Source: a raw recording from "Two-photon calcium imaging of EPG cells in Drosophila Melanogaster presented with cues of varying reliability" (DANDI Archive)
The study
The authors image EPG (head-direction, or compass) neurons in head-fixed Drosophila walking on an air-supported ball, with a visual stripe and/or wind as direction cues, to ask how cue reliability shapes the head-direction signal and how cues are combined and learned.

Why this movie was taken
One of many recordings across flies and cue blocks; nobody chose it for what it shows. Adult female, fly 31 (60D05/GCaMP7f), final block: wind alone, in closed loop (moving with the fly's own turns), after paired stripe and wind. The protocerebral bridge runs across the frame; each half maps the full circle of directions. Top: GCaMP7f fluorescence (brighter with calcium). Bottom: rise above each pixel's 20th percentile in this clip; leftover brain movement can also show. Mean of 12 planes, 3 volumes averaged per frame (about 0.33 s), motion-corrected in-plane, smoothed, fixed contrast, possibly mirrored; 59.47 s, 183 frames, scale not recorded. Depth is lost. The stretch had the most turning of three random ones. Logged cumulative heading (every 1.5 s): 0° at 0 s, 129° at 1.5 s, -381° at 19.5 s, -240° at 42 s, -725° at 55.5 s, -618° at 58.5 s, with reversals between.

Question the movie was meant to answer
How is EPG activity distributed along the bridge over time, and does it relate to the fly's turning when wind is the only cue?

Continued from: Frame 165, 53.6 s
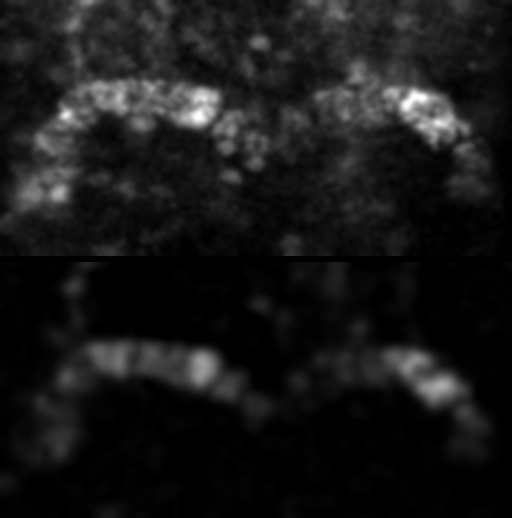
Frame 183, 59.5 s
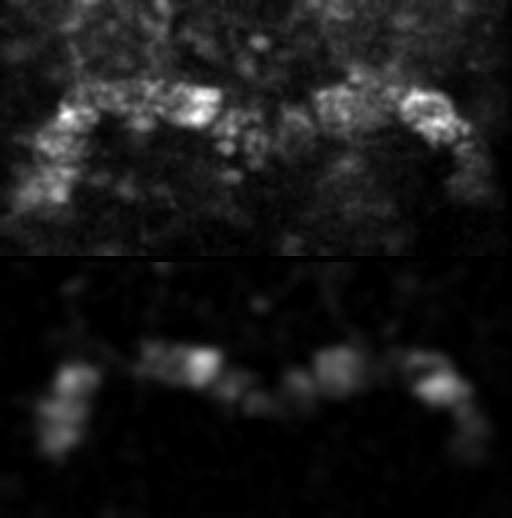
The compass now agrees closely with logged turning. By 54.6 s the EPG bump has continued toward the midline in the first half and the far lateral end in the second; it turns back gently by 55.5 s as the first half's remaining lateral signal fades. Heading there is −725°, only 5° from the start modulo a full turn, and the bump is about one glomerulus from its starting sites, supporting an offset that is preserved overall after about two net laps.

By 56.5 s the first half's middle glomeruli join; little changes by 57.5 s, then by 58.5 s the glomerulus just medial to the shoulder leads, with the second half shifting toward the midline. Heading rises 107° from 55.5 to 58.5 s and the bump moves about 118° the matching way. Neighbouring recruitment fits PEN drive. Wind may limit drift, but self-motion alone could explain this stretch.

The bump then speeds up: the shoulder leads at 58.8 s and the lateral arm at 59.2 s. By 59.5 s the shoulder and arm are still moderately active, the glomerulus just medial to them is dark, and those beside the midline and the medial site have lit. The bump has probably gone on across the map's edge in the same direction; heading is not logged this late.

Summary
EPG neurons hold the fly's heading as a bump of activity. From other work, local excitation and broad inhibition sustain the bump, PEN neurons shift it during turns (PMC5440168), and sensory inputs anchor it, including wind through ER1 and ER3a ring neurons (PMC12724720). Here it appeared as two copies, one per bridge half, usually moving together. It swung about 75° by 2 s and returned, then wrapped past the map's edge at 7.5–8.5 s. It stalled while the fly turned on, and shifted suddenly at 12.1–12.4 s. It swung through the middle glomeruli with turns at 14.4–15.0 and 17.3–17.6 s, was spread out at 19.0–19.9 s, and went out and back at 21.6–22.9 s. From 23.5 to 31 s it swung either side of one heading, left by 32.0 s and returned by 34.6 s. At 41.5 s it crossed the edge to a site that did not fit the fly's heading, and left it from 43.8 s. It crossed the edge again by 48.4 s, lagged until 52.6 s, then swept through the middle, reversed with the fly and was crossing the edge again at 59.5 s.

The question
EPG activity usually formed one matching pair of peaks, broadening during fast movement, and its position followed heading for most of the minute. Taking heading modulo a full turn and one fixed offset, the bump stayed within 60° of the logged heading in about four fifths of frames, with a typical error of 30°. Their circular agreement was 0.68, against at most 0.40 when one record was shifted in time by 8 s or more. Most swings matched the sign of the turn, but several were larger than the logged change.

Tracking failed at 11.8–12.1 s, briefly near 19.9 s, and at 41.5–44.4 s, with errors above 100°. The bump realigned by about 13 and 46 s, moving, by the route inferred, opposite to or without a logged turn. Turning signals alone explain that poorly. An outside cue such as wind could have reset it, but heading was logged only every 1.5 s, a jump is possible, and there is no wind-off control here, so anchoring to wind is suggested, not shown.

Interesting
1. The bump was sharper when it moved slowly, while total bridge fluorescence barely changed. In other flies bump amplitude rises with turning speed (PMC9729112), so this may be mostly averaging and slow GCaMP7f; some apparent brightening is also the bump reaching brighter glomeruli. Moderate confidence in the pattern, low in a neural cause. Test by modelling indicator kinetics, or with voltage imaging.

2. Activity spread over most glomeruli at 19.0–19.9 s without losing total signal, as the fly reversed direction. Averaging of a quick reversal, or lower heading confidence, could cause it; a pause in turning fits poorly. The similar profile at 47.4 s came during an edge crossing. Test at full volume rate, and ask whether offset changes afterward.

3. The bump stalled or settled in one lateral region three times (9.5–11.8, 43.1–43.8 and 48.4–52.6 s). In the first and last, the fly turned on by about 100° or more, and in the second the bump was misplaced. The ring may have a sticky position there, or wind may hold the bump more firmly at some headings. Low confidence from one fly and one minute. Test by comparing where bump and heading linger across blocks, and by rotating the wind to a new bearing.

